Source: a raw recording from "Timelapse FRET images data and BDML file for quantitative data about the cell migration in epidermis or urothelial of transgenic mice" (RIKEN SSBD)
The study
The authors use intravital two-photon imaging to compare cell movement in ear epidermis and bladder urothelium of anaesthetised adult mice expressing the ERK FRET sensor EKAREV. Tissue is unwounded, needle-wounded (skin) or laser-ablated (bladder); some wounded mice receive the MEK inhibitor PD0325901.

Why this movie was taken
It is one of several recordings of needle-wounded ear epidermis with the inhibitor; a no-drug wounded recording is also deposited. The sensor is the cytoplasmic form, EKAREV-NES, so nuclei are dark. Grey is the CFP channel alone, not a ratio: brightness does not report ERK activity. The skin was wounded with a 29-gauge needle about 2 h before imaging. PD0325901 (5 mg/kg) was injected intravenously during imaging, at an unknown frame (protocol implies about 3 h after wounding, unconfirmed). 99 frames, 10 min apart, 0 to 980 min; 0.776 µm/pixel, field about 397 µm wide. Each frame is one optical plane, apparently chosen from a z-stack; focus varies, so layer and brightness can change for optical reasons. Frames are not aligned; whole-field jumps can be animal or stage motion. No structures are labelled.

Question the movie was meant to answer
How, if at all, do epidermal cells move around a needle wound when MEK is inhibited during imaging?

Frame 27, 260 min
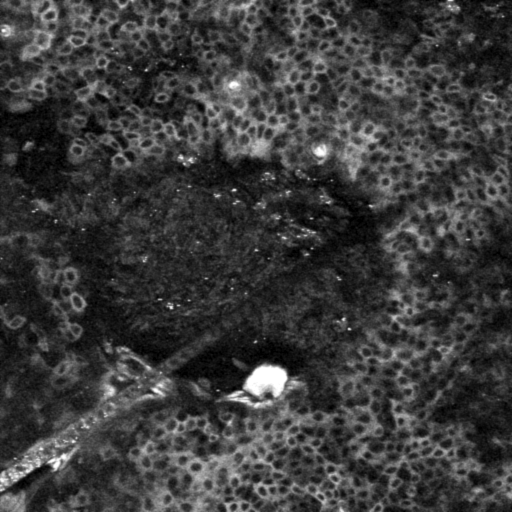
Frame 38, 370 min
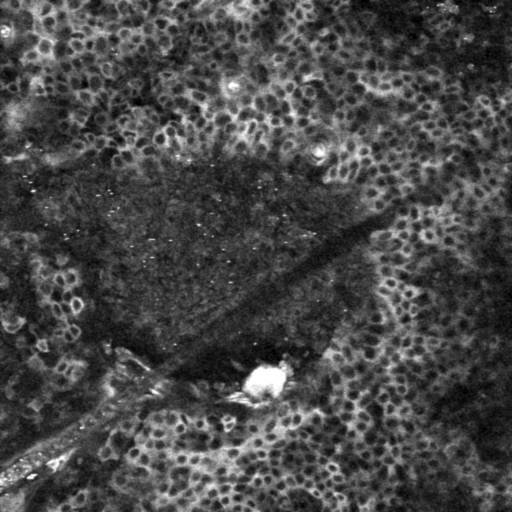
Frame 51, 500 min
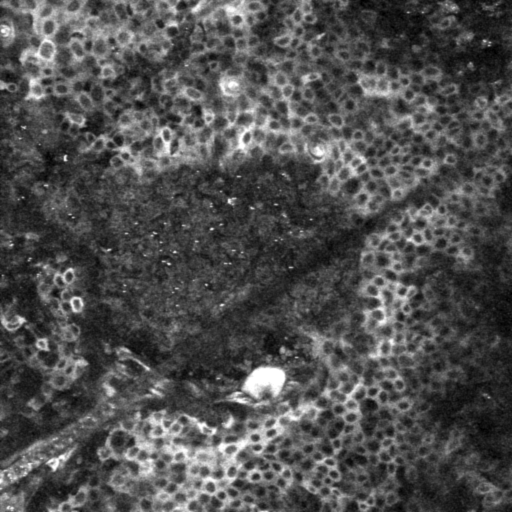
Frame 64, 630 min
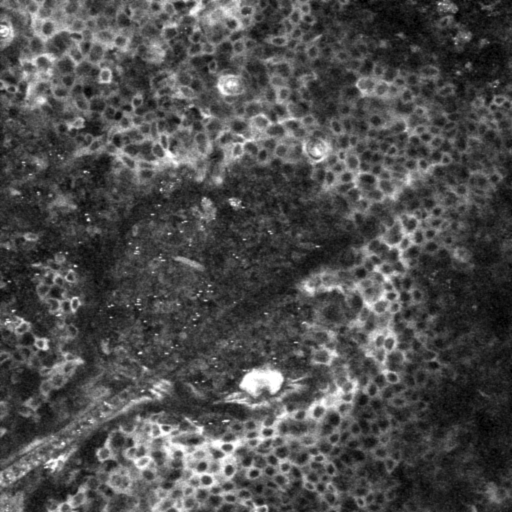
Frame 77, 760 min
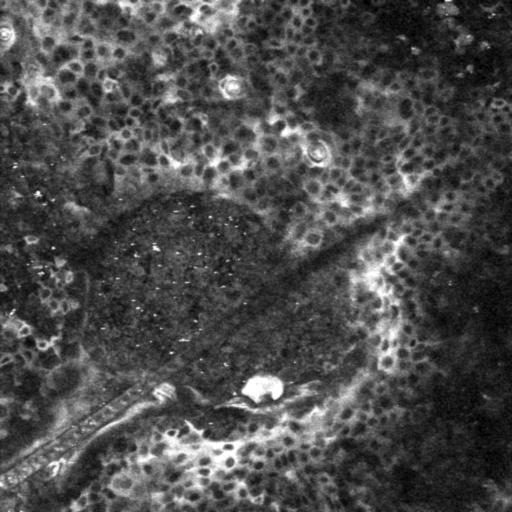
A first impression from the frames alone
Migration comes in two bouts with a slow interval between them. Seen: earlier tracking gave about 6 µm/h at 260-370 min, about 2 µm/h at 420-470 min, about 6-9 µm/h at 630-760 min, then 3-5 µm/h. Cells far behind the rim slow and speed up too, so edge optics do not explain it. Inference: the dip and recovery could reflect partial MEK block followed by drug clearance, a switch to ERK-independent crawling, or a crowding or adhesion limit that later yields. A steady ERK-independent crawl would not predict recovery. The injection time and ERK ratio are missing, so the cause is open.

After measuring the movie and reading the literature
Wound-edge skin sheet pauses, then moves again
In one of three wounded mouse ears given a MEK-blocking drug, the skin cells on the right and lower right of the wound moved toward it, slowed within about an hour of one another roughly six and a half hours into imaging, and sped up again about four hours later, for a reason the movie cannot show.

The cause of this pause cannot be tested here: the injection frame and FRET ratio are missing, and the pattern is clear in one of three inhibitor movies. The pause itself is real.

On the right and lower right of the wound the keratinocyte sheet migrates in two bouts. With frames registered on two hair follicles, flow toward the wound rises from zero to 5-6 um/h at 300-360 min, drops to 1-2.6 um/h at about 420-560 min, and returns to 4-8 um/h at 700-760 min. Tracks carried through both bouts agree: medians 5.3, 2.0 and 6.0 um/h, and 73% of 484 kept tracks (from 860 seeds) both slowed and recovered. Only 2 of 6 sectors show it clearly; the top and left hardly migrate.

Each frame is a single plane chosen from a z-stack, and focus drift was not measured. It could distort speeds, and a steady plane could itself improve matching during the slow interval. It is unlikely to produce the whole pattern: tracks travel a median 40 um and nuclear spacing is nearly constant until 700 min.

Slowing is close to simultaneous: half of 468 tracks reach half-fall at 385-395 min, with almost no dependence on distance, to within the few tens of minutes that smoothing allows. Restart is spread over 585-695 min. Near-rim cells on the right speed up first in region curves, and tracks show a weak trend (rho 0.33), but eight pooled distance bands show no order. An edge-first restart is therefore only suggested.

The single untreated wound starts at about the same time, 200 min, and keeps a plateau until closure. One inhibitor movie slows modestly in its rear band after a stage jump at 310 min without clear recovery; the other is short and barely moves.

The most likely reading, at about even odds, is systemic MEK block of a sheet already migrating, then recovery. Near-synchrony suits a blood-borne agent, and the lab's dose blocks bladder ERK within 25 min. A focus excursion at frame 34 hints at handling near 330 min. Against this, the protocol implies injection near 60 min, five hours before the slowing. A temporary change in temperature or perfusion is not excluded; the wound bed also flickers slightly less during the pause.

That ERK inhibition perturbs epidermal wound migration is known (PMC7383902). What is left as new is the timed pause and recovery. The probable source paper, Sano et al. 2018, could not be opened. The injection log and FRET/CFP ratio would decide; then vehicle injection and a second dose before 560 min.

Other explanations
1. Systemic physiology (temperature, anaesthesia, perfusion), ~22%. For: near-synchrony; wound-bed lag-1 correlation rises from 0.62 (300 min) to 0.71-0.73 (400-540), so the bed may also quieten, though focus could do this. Against: the one untreated movie has no pause.
2. Drug given near 60 min, with mechanical or ERK-independent pulses (jamming, adhesion, debris), ~20%. For: protocol time; some edge bias in restart. Against: a jam spreading from the edge should give delay with distance, not seen; nuclear spacing hardly changes.
3. Focus, layer choice, registration or matching, ~5%. Planes were chosen from z-stacks and the rate of focus drift was not measured; a steady plane would itself raise matching quality in the slow interval. Against: median net travel is 40 um, more than an oblique cell column in thin ear epidermis could give (established knowledge), and the separate landmarks do not show the pattern.
4. Irregular frame intervals, ~3%: record gives regular timestamps; about 20 much shorter intervals would be needed.

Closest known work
Nearest opened: PMC7383902 (matching passages), same lab's review: ERK waves start at the epidermal wound edge and drive followers; inhibiting ADAM, EGFR or ERK perturbs waves and migration. Same: ERK-dependent collective migration. Left as new: a timed pause and recovery in the same cells, in one animal, cause unproven.
PMC4337632 (passages opened): ERK waves parallel to the mouse skin wound edge, imaged from 12 h after wounding; no pause in passages read.
PMC5112504 (passages opened): PD0325901 5 mg/kg iv 10 min before high pressure, ERK blocked at 15 min of it; duration not given in passages read.
PMC7723264 (passages opened): scratch-wound basal cells ~3 um/h near the edge, half that >1 mm away; no inhibitor or pause in passages read.
PMC7892579 (abstract only): model of ERK-wave-driven sheet migration.

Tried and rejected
First landmark coordinates were wrong and followed cells; redone. One PIV run gave no output and was replaced. Edge-to-rear restart failed in pooled radial bands and was demoted. Tracking failure, drift and a layer switch (spacing as proxy only) are disfavoured. CFP brightness was not used to time the drug. Not tested: distance from the moving rim, focus-drift rate, non-overlapping tracks. Searches for duration of the block found nothing usable.

